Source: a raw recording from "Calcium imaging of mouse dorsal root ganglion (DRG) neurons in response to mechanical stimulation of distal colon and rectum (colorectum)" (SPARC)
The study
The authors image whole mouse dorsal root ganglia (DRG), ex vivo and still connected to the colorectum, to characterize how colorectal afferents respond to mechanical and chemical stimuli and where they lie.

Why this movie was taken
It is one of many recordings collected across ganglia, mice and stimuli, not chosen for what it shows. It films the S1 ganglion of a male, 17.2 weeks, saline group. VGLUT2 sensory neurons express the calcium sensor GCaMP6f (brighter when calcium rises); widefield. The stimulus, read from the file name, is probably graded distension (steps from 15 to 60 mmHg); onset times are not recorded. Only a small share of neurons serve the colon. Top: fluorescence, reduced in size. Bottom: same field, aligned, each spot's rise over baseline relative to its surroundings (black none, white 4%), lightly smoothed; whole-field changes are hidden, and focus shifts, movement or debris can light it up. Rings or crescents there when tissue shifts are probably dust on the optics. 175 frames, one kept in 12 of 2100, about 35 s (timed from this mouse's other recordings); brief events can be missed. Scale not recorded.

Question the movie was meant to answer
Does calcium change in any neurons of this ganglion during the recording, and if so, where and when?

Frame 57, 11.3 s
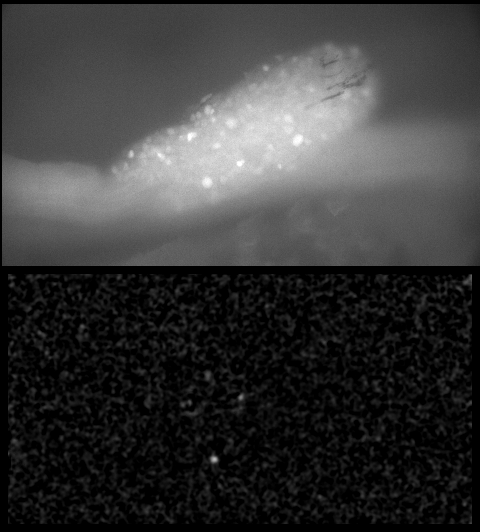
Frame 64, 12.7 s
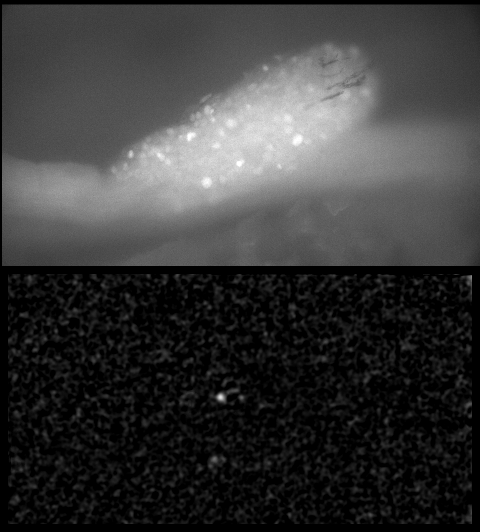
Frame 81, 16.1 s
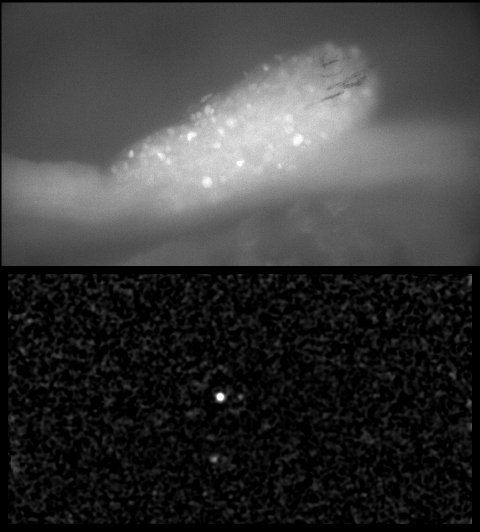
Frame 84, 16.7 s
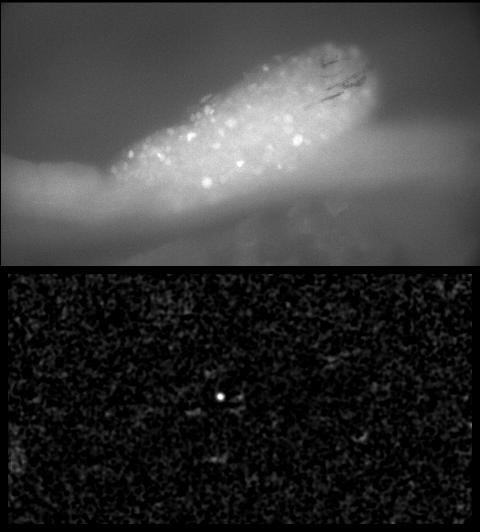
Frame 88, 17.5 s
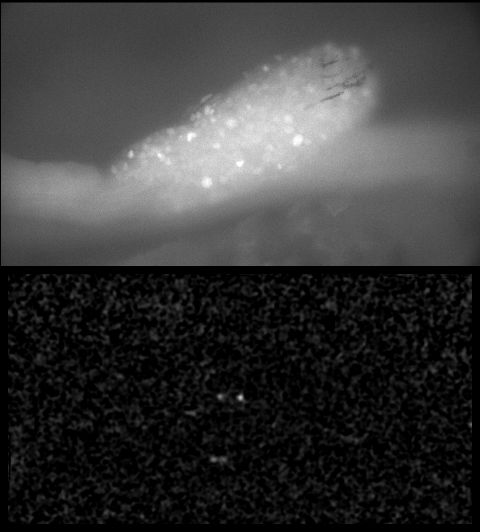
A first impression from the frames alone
The mid-ganglion neuron's large volleys fill one displacement hold and end as the tissue returns. Against the inferred clock, this cell first flashes about 0.6 s after the second hold begins, fires its two 11-12% volleys during that hold, and starts its uninterrupted decline at 16.1 s, when the tissue returns. It decays through the rest interval. That resembles a mechanosensitive response that stops on release. However, the larger third hold brings only a brief flash at 20.9 s, with another at its release (22.7 s), and the fourth brings nothing separable. A response that peaks at a middle step and then fails would be unusual for pressure coding. It could reflect adaptation, conduction failure, a different receptive-field load, or chance overlap with ongoing bursts.

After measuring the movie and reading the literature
A gut-nerve cell fires mainly at second stretch
In two of two stretch recordings of one mouse sacral ganglion, the same nerve cell was most active during the second of four growing stretches of the gut and mostly quiet at the larger ones, but two recordings cannot show that the second stretch caused it.

The tests that would settle this cannot be run here: there is no pressure trace, no shuffled steps, no full-rate data and no third repeat. One cell was counted, in two of two distension recordings.

As the colorectum is distended the ganglion shifts, and the alignment borders give a clock of four holds of about 5 s with rising displacement. The paper's steps are 15, 30, 45 and 60 mmHg for 5 s, so the second hold is probably 30 mmHg; the order is inferred.

The cell is quiet in the first hold, rises at 11.7 s, peaks near 13.5 and 15.5-16.1 s at 8-9%, declines from 16.1 s, then flashes at 20.9 and 22.7 s, with nothing separable in the fourth hold. In this movie it is calcium rather than motion: it rises and falls while tissue is still, as a compact spot.

In the other distension recording of the ganglion, a separate trial on the same clock, the cell again starts at about 11.5 s and is strongest in hold 2, with one flash in hold 3 and a 2% bump in hold 4. Shift tests give p = 0.011-0.017 there and 0.004-0.008 jointly across four ROIs, or 0.019 jointly if any hold may win. The release part fails: the last large volley peaks at 14.7 s, before the tissue returns.

Several measurements go the other way. The main movie alone gives p = 0.063-0.069. The two trials' correlation, 0.50, is not beyond shifts (p = 0.10). The cell flashes in both shear recordings, and in one of them hold 2 of the same clock is also its highest window, though weaker (1.7%); jointly shear gives p = 0.20-0.24. Sharpness falls 7% and 13% by the fourth hold, so small events there may be missed.

Could the processing have made it? The preference survives four ROIs on the unfiltered top panel, so the rise-over-baseline display did not create it. Keeping one frame in 12 can miss brief events, and alignment moves dust, most visibly in the repeat, where the within-hold spot is faint.

Seen: the activity, and its hold-2 maximum in 2 of 2. Inferred (about 0.55): the step drove it. Chance overlap of bursts remains at about 0.35. Untested: why it fades; adaptation over ascending steps or changed wall load is simpler than tuning to a middle pressure, although pelvic colorectal muscle afferents are reviewed as slowly adapting.

The source papers have no class for a middle-step cell in what I read. The nearest paper, on cat bladder, notes that some afferents decrease firing or plateau at high pressure. What is left as new is one possible colorectal example.

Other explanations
1. Ongoing or weakly evoked bursts that fell in hold 2 twice (about 0.35). For: A flashes in both shear movies; B and C burst at all phases; B peaks in hold 2 of main but not of Lyr1_2. Against: A never exceeds 1.4% before 11 s in either distension movie, and hold 2 holds its longest activity both times. Shear onset times are unknown, so its flashes there may be evoked.
2. Loss of focus hiding continued firing in holds 3-4 (about 0.07). For: sharpness falls 7% and 13%. Against: 4% flashes seen in hold 3 of both movies; C still flashes at about 25.5 s in hold 4 of main. Attenuated small events cannot be excluded, more so in Lyr1_2.
3. Dust, motion or misregistration (about 0.03). Against: change while tissue is still and a compact spot. For Lyr1_2 the across-hold spot (5.3%) shows dust rings beside it, and only the hold-3 flash (4.0%) is a clean spot.
4. Conduction or depolarisation block, or a non-colonic pelvic afferent pulled by the colon: not separable.

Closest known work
Nearest: PMC4983075 (opened, passages): cat bladder afferents recorded in sacral DRG; its introduction says some fibres decrease firing or plateau at high pressure, and it measures dependence on prior activity. Same principle; organ, species and method differ. Left as new: one possible colorectal S1 example in mouse, seen in 2 of 2 recordings.
PMC7991386 (opened, most read): same preparation, stimulus and sensor; classes by threshold only.
PMC6513768 (opened, passages): same 5 s steps and class rules; S1 has LT and HT muscular and mucosal cells, no muscular-mucosal; no middle-step preference in what I read.
PMC13254814 (opened, passages, preprint): mouse bladder; one type plateaus during slow filling, rare constitutively firing units inhibited by noxious stimuli.
PMC6288476 (opened, passages): review; pelvic muscular colorectal afferents adapt more slowly than splanchnic ones.
PMC3791392 (opened, passages): stretch-activated endings in mouse colon; no loss at larger stretch in what I read.

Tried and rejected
Stop at release as a rule: absent in Lyr1_2. Neighbour B as a second such cell: its hold-2 peak is absent in Lyr1_2. The two distension movies as one simultaneous trial: B and C are uncorrelated at zero lag (-0.05, 0.14) and displacement differs (8 and 9 px); best lagged correlations among 81 lags are 0.47 at 6.2 s for B and 0.28 at -6.2 s for C, in opposite directions, so no common offset. Spot D beside a dust ring: insecure, set aside. T13 and L5 searched: spots outside the bright ganglion in T13, and in L5 mostly spots that follow displacement; uninformative. A first search failed on panel layout.

